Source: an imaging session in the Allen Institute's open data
# Two sudden flips among the interneurons of visual cortex

Twice in one hour, inhibition in the upper layers of this mouse's visual cortex changed hands. Within a few seconds, about a fifth of the inhibitory neurons became strongly active and another seventh fell back, to baseline the first time and by half the second. They stayed that way for a minute or more. Largely the same cells took the same sides both times, and again when the stimulus was switched off at the end of the hour. During the first two events, however, the stimulus was still on the screen and the cells were still reporting it.

The mouse was at an early stage of learning a visual task, and she alternated between working and running. Both flips came soon after such a switch, but her many other switches produced no flip. While running she ignored the task, yet her interneurons registered each change as strongly as before, and her legs faltered at most of them.

## The circuit and the experiment

Inhibitory interneurons divide the control of cortex among several families. From other work, parvalbumin cells restrain the cell bodies of excitatory neurons, and somatostatin cells restrain their dendrites. VIP cells and somatostatin cells inhibit each other. Layer 1, just under the surface, holds neurogliaform and related cells that inhibit dendritic tips slowly. Which family is active therefore determines where inhibition lands.

In this six-month-old female mouse, inhibitory neurons of all families carried the calcium indicator jGCaMP8s. The session followed 745 of them in primary visual cortex, in eight planes 400 µm wide and 36 to 266 µm deep, about 11 times a second. I treat the two top planes (203 cells) as layer 1 and the rest as layer 2/3. Activity is given as ΔF/F, the fractional rise in fluorescence over baseline. The cells' molecular identities are unknown, so every family name attached to them below is a guess.

The mouse stood head-fixed on a wheel, facing a stationary grating. Every 7 to 64 s (median 10 s) the grating turned by a right angle. A lick within one second earned water and counted as a hit, whereas licking early postponed the change. She received five free drops at the start, and one after any ten misses in a row. There were 289 presentations of four gratings. By the published protocol, those called 0° and 180° have the same orientation with black and white exchanged, as do 90° and 270° (Groblewski et al., 2020, PMC7324787).

A change excited 69% of the interneurons and suppressed 10%. The population burst peaked at 0.2 s and had halved by about 0.75 s. It recruited 56% of layer 1 cells and 76% of cells at 145 µm or deeper.

## 1. Two sets of interneurons trade places within seconds

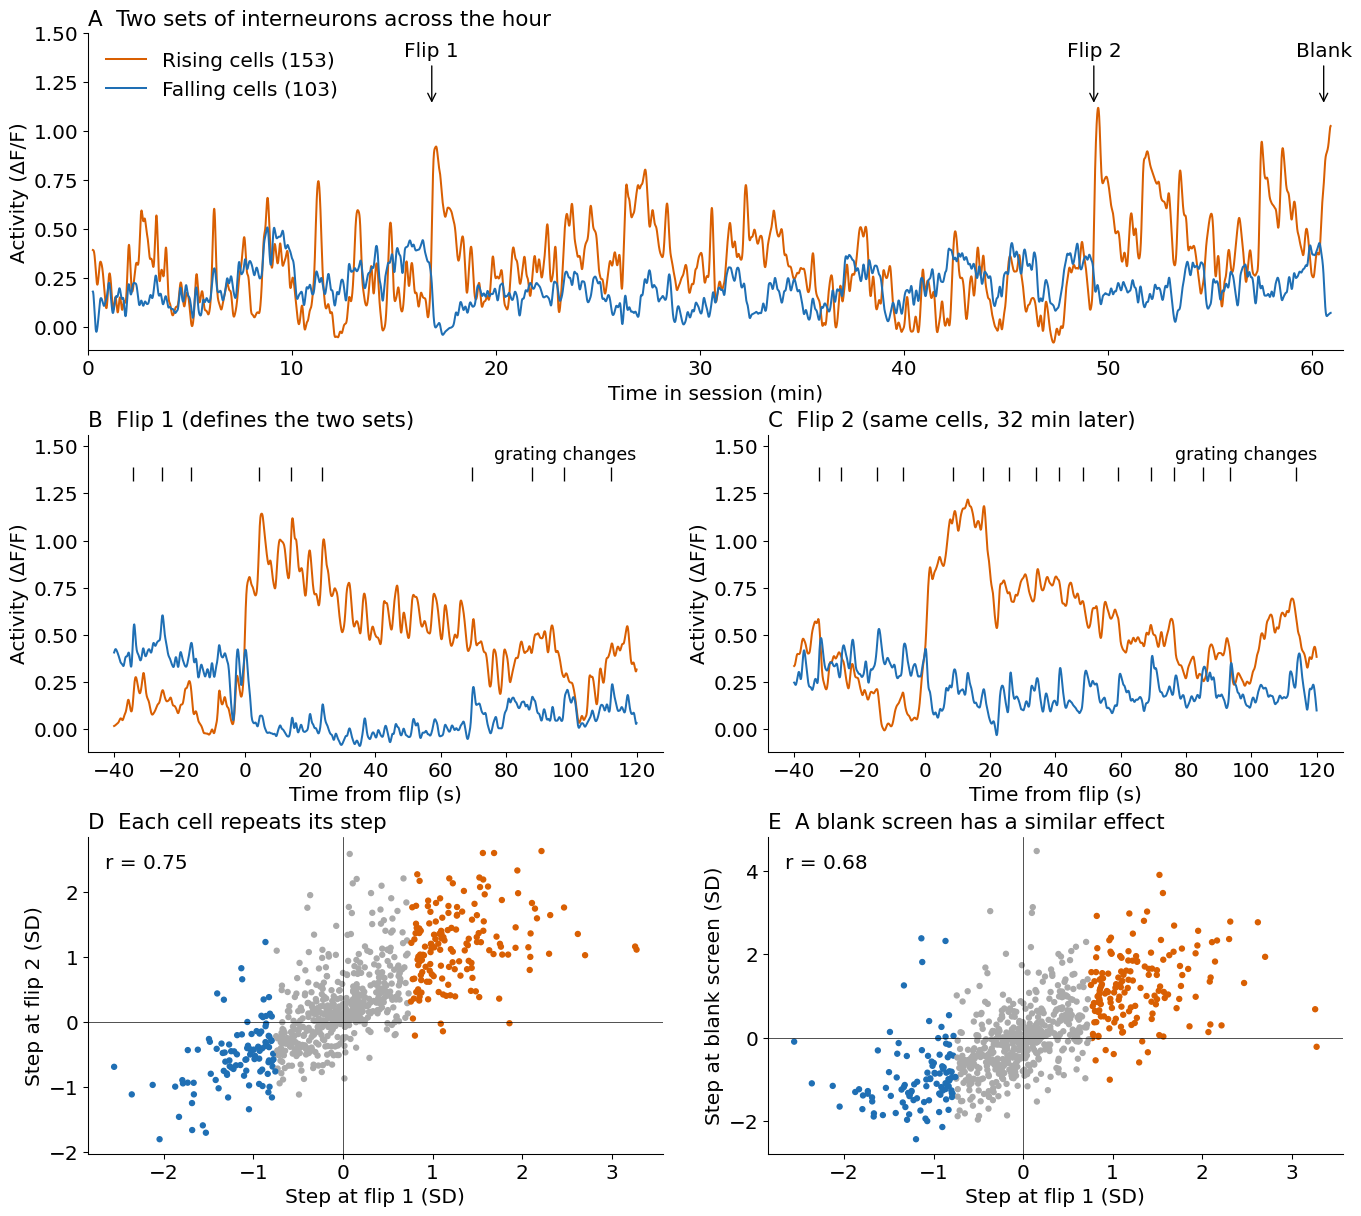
The first flip came at 17 minutes and the second at 49 minutes (panels A to C). Each took 3 to 5 s and reached all eight depths within roughly a second. Neither began at a grating change or a reward. They were the two largest minute-to-minute rearrangements of the population while the task ran.

At the first flip, 153 cells rose and 103 fell by more than three quarters of their own standard deviation. These two sets are the ends of a continuum. From the minute before to the minute after, the rising cells went from 0.16 to 0.71 ΔF/F, and the falling cells went from an unusually high 0.39 to zero.

At the second flip, 97% of the rising cells rose again, on average from 0.27 to 0.79. Of the falling cells, 87% fell again, from 0.35 to 0.17, only a little below their average for the hour. Across all 745 cells, the two steps correlated at 0.75 (panel D). The rising cells subsided over one to two minutes.

The rising cells also made about ten smaller jumps, which the falling cells barely followed. Those at 26, 52 and 57 minutes lasted a minute or so and resembled the first flip (correlations of 0.54 to 0.66). Across the hour the two sets were only weakly opposed, correlating at about −0.1, or −0.3 allowing for running. The flips are thus the extreme cases of a recurring surge.

Running does not explain the rise. Both sets were ordinarily more active when the mouse ran (correlations of 0.42 and 0.47 with speed), and she ran more slowly after each flip. Slowing does account for about 30% of the first fall and 10% of the second. The first flip came 17 s after a free drop had ended a bout of running, but her eight other returns to work brought no comparable rise. The second came a minute and a half after her last hit.

A shift of focus is unlikely. From one minute to the next the neuropil, the mesh of processes around the cell bodies, changed in brightness by 3% or less, while the rising cells brightened by about 22% before any correction. Nearest neighbours stepped almost independently (correlation 0.06), and the imaging planes ended the hour within 1 µm of where they began.

## 2. The flip favours cells that prefer a blank screen

A cell's side in the flip tracked how it treated the grating. On missed changes, where no reward complicates the response, the falling cells gave a burst of about 0.19 ΔF/F. The rising cells gave only a blip and then sank 0.08 below their previous level. When the grating was removed for the last 20 s of the session, 94% of the rising cells rose and 90% of the falling cells fell. Each cell's response to that blank screen correlated at 0.68 with its step at the first flip (panel E), or 0.52 after discounting a surge that began six seconds earlier. The blank period at the start of the session gave a weaker match, 0.33.

The two sets also differed in depth. In layer 1, 28% of cells were rising cells and only 4% were falling cells. At 200 µm and below, the shares were 14% and 17%.

This resembles a known opposition. VIP cells favour weak stimuli and are suppressed by high contrast, somatostatin cells have the opposite preference, and each inhibits the other (Millman et al., 2020, PMC7591255). My reading is that the rising set contains VIP and layer 1 cells, and the falling set is rich in somatostatin cells, though it could also hold parvalbumin cells. Mutual inhibition could help tip the balance quickly. If so, a flip briefly relieves the dendrites of excitatory neurons of somatostatin inhibition, while layer 1 inhibits their tips more.

What gave the push is unknown. One candidate is a surge of arousal, delivered by acetylcholine or noradrenaline. Another is a squint or a blurred eye, which would weaken the image. Both flips began around unrewarded contacts with the water spout, so grooming is possible. No pupil or eye measurements were available to decide.

Vision continued. All ten gratings shown in the minute after the two flips could be identified from the interneurons, and the average burst at a change was not reduced. The sustained, grating-specific pattern weakened, but only from an unusually high level to about its usual one. The flips also had no consistent consequence for performance. The first was followed by 24 hits in a row, and the second by no hits at all.

## 3. The mouse brakes for changes she does not report

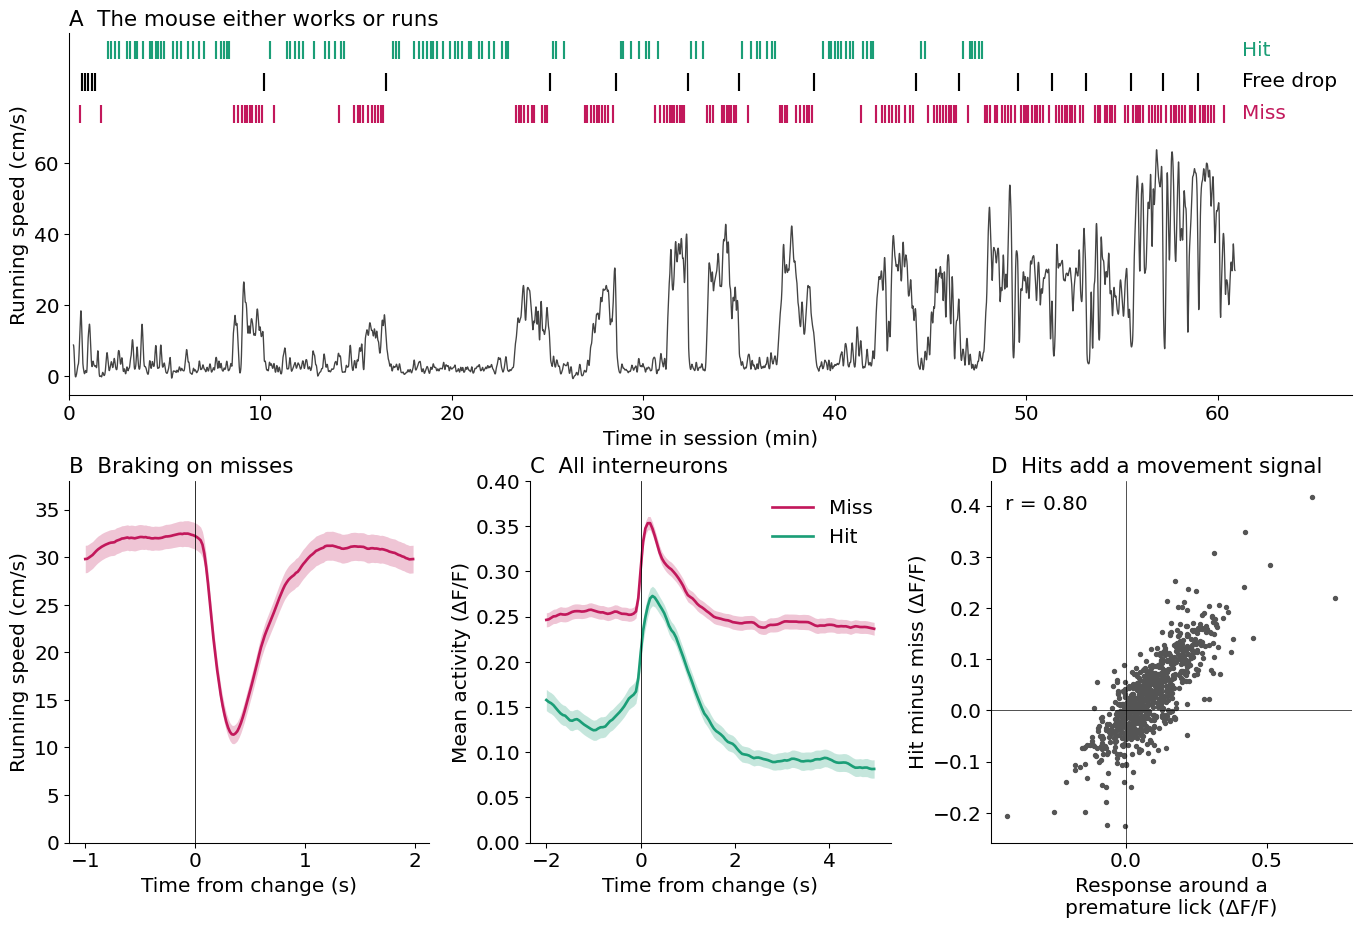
The mouse either worked or ran (panel A). She hit 99 of 123 changes that found her standing or moving slowly, and only 5 of 146 that found her running faster than 10 cm/s. When working she was responding to the stimulus. In the first 48 minutes she hit 85% of the changes that followed a reward, whereas her habit of speculative licking would have yielded about 30%. Her typical reaction time was 0.7 s.

Once she had missed twice in a row, she never resumed work unprompted. A free drop brought her back nine times out of nine, each time with a hit on the very next change. After 48 minutes and about 1.1 mL of water, six more free drops all failed, although she still licked at them.

Most missed changes still registered. On the 133 missed changes during running, her speed began to drop within about 0.1 s. It fell from 32 to 11 cm/s by 0.35 s and had largely recovered at one second (panel B). She slowed by more than 30% on 83% of these changes, against 18% of comparable moments without a change. She still braked on 48 of 63 after giving up the task for good.

A sudden flash is known to arrest locomotion through the superior colliculus (Cell Reports, 2024, PMC11290320). This braking may be a similar reflex, or a learned pause for water. Its depth bore little relation to the size of the interneuron burst. The change evidently reached her motor system, and what came and went was probably her willingness to lick for it.

## 4. Interneurons signal the change equally on hits and misses

The interneurons were more active when the mouse was off task. They averaged 0.25 ΔF/F before misses and 0.14 before hits (panel C). During the 48 minutes in which she alternated, 59% of cells were reliably more active before misses and 4% before hits. Much of this is probably the known excitation of interneurons by locomotion (Pakan et al., 2016, PMC5030095). Among trials with little movement the gap halved, but only 12 misses qualified. Average activity gave no warning that she was about to quit. It stayed flat over her last three hits and rose only as she began to run.

Measured from the level just before the change, the first quarter second of the visual response was the same: 0.091 ΔF/F on hits and 0.090 on misses. Out to 0.6 s, hits gave the larger response, 0.11 against 0.08. That extra activity could be mistaken for a sign of detection, but the same pattern appeared with no change on the screen.

While waiting, the mouse made premature bouts of licking roughly every five seconds, typically preceded by a small push on the wheel. Across 200 such bouts, 66% of the interneurons became more active. They reached half their peak 0.4 s before the tongue touched the spout, in step with the wheel. A cell's response to these futile licks predicted its extra response on hits with a correlation of 0.80 (panel D).

Hits therefore seem to combine an unchanged visual burst with a widespread signal for starting to move. That signal could come from motor areas, from arousal, or from eye movements that shift the image. There is no sign that working strengthens the first visual response, although misses came almost entirely during running, and a boost from running could hide one from working.

## 5. Half the interneurons keep track of where the stripes lie

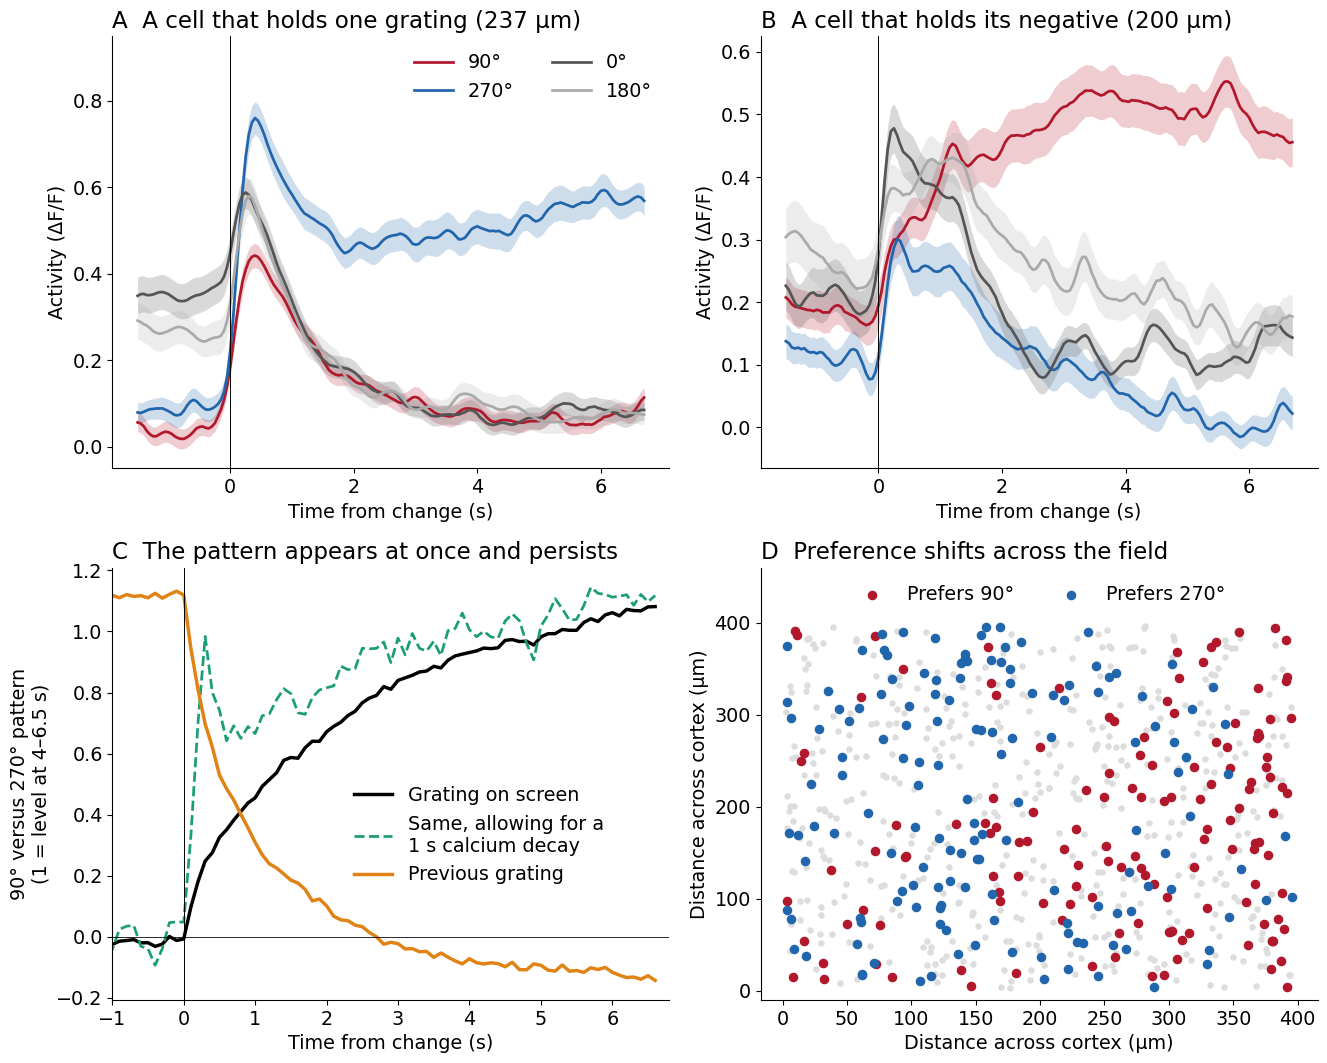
Mouse interneurons are usually described as broadly tuned, because they pool input from many differently tuned neighbours. Yet 4 to 6.5 s after a change, 50% of these cells reliably distinguished a grating from its black-white negative in at least one of the two pairs, against under 1% expected by chance. By comparison, 34% distinguished the two orientations, which is the difference the task rewards.

Some cells burst for every grating and then stayed active for only one (panels A and B show two of the clearest). The preferences held from the first half of the session to the second (correlations of 0.73 and 0.75 for the two pairs), and they were equally common without correcting for neuropil. About 40% of cells in the top three planes had such a preference, and about 60% at 170 µm and below.

The information was there from the start. In the first 0.6 s only about one cell in ten distinguished a grating from its negative, but the population already identified which of the four was present on 90% of trials held out for testing. It scored 96% at 4 to 6.5 s, equally well on hits and misses, and still 92% at 12 to 15 s.

In fluorescence, the pattern took about a second to reach half strength and was still climbing at 6 s (panel C). Much of that rise is probably calcium accumulating. Assuming that calcium decays over about a second, the underlying activity reached 70% of its later strength within the first half second, and estimates of spiking showed no slow start at all. Calcium cannot explain why the pattern persists.

The preferences formed a rough map (panel D). Among cells that distinguished 90° from 270°, the share preferring 90° rose from 25% in one third of the field to 74% in the opposite third. The gradient ran the same way in shallow, middle and deep cells. The other pair of gratings gave no clear gradient, and neither did orientation.

The likely mechanism is that the stripes are laid out across the cortical map of visual space. Neighbouring cells then look at the same bright or dark bar, and pooling local input preserves that information. Mouse visual cortex also has patches dominated by light-responsive or dark-responsive input (Nature Communications, 2022, PMC9072422), which could contribute. Small eye movements may keep the response from fading. Whatever the source, a stationary pattern leaves a lasting, spatially patterned imprint on inhibition.

## 6. The previous grating leaves a faint negative trace

The old grating's pattern faded to nothing about 3 s after a change (panel C above). This lingering is probably calcium clearing, because in estimates of spiking the pattern vanished at once. After a 90° or 270° grating, the fluorescence pattern then turned negative, to about 10% of its full size. Cells that had favoured the old grating now tended to be a little less active, mainly in layer 2/3. The other pair showed a reversal of about 5%, too small to be sure of.

At 5 to 6.5 s, the population still revealed which of the two possible gratings had come before on 80% of trials, or 60% from the noisier estimates of spiking, where chance is 50%. By 10 to 12 s this had dropped to 57%, close to chance.

Leftover calcium may carry some of this memory, but it cannot reverse a sign. The reversal looks like a faint negative afterimage, perhaps caused by adaptation somewhere between retina and cortex. The overall burst, in contrast, hardly depended on how long the old grating had been up, measuring 0.09 ΔF/F after waits under 8 s and 0.10 after waits over 14 s.

## 7. A few layer 1 cells are active in rare, long bursts

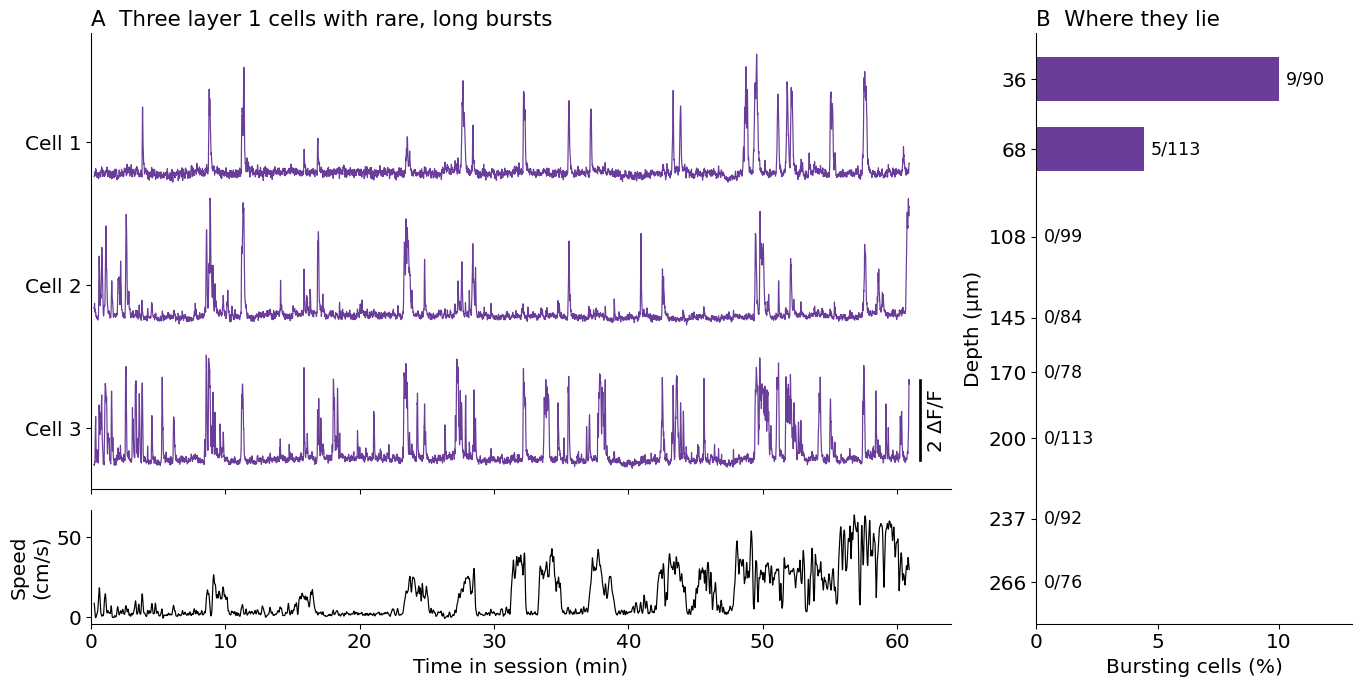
Most interneurons fluctuated continually with the population. Fourteen, at the end of a continuum, spent most of the hour near baseline and then erupted to 1.5–3 ΔF/F. Each did so 12 to 50 times, typically for about 11 s from start to finish. The most extreme (Cell 1) was almost flat apart from 17 bursts.

All 14 lay in layer 1, nine of them only 36 µm deep, although layer 1 held just 27% of the cells. A looser definition gave 25 cells, of which 19 were in layer 1. Deeper cells could be just as strongly active, but seldom with such long silences.

These cells shared some bursts and had others alone (median correlation between pairs, 0.35). The three shown, the cleanest examples, were mostly active during running, yet they stayed silent through much of it. Others burst mainly while the mouse stood still.

Their position suggests neurogliaform cells or their relatives. Neurogliaform cells can sum input slowly and then keep firing after it ends (Suzuki et al., 2014, PMC3952511). A high threshold for a shared arousal input would produce similar traces, and calcium alone cannot separate the two accounts. Either way, the dendritic tips near these cells probably receive part of their inhibition in occasional episodes lasting many seconds.

## What one hour can show

In this mouse, the same interneurons carried a brief signal that something had changed, a lasting image of the stripes, and a broad signal for movement. Beneath these ran slower surges among the cells that the grating suppresses. Only twice did the cells that it excites fall sharply at the same moment without a change on the screen, so the frequency and cause of such flips remain open. The interpretation makes a direct prediction: molecular labelling of these cells should place VIP and layer 1 types on the rising side and somatostatin cells on the falling side.

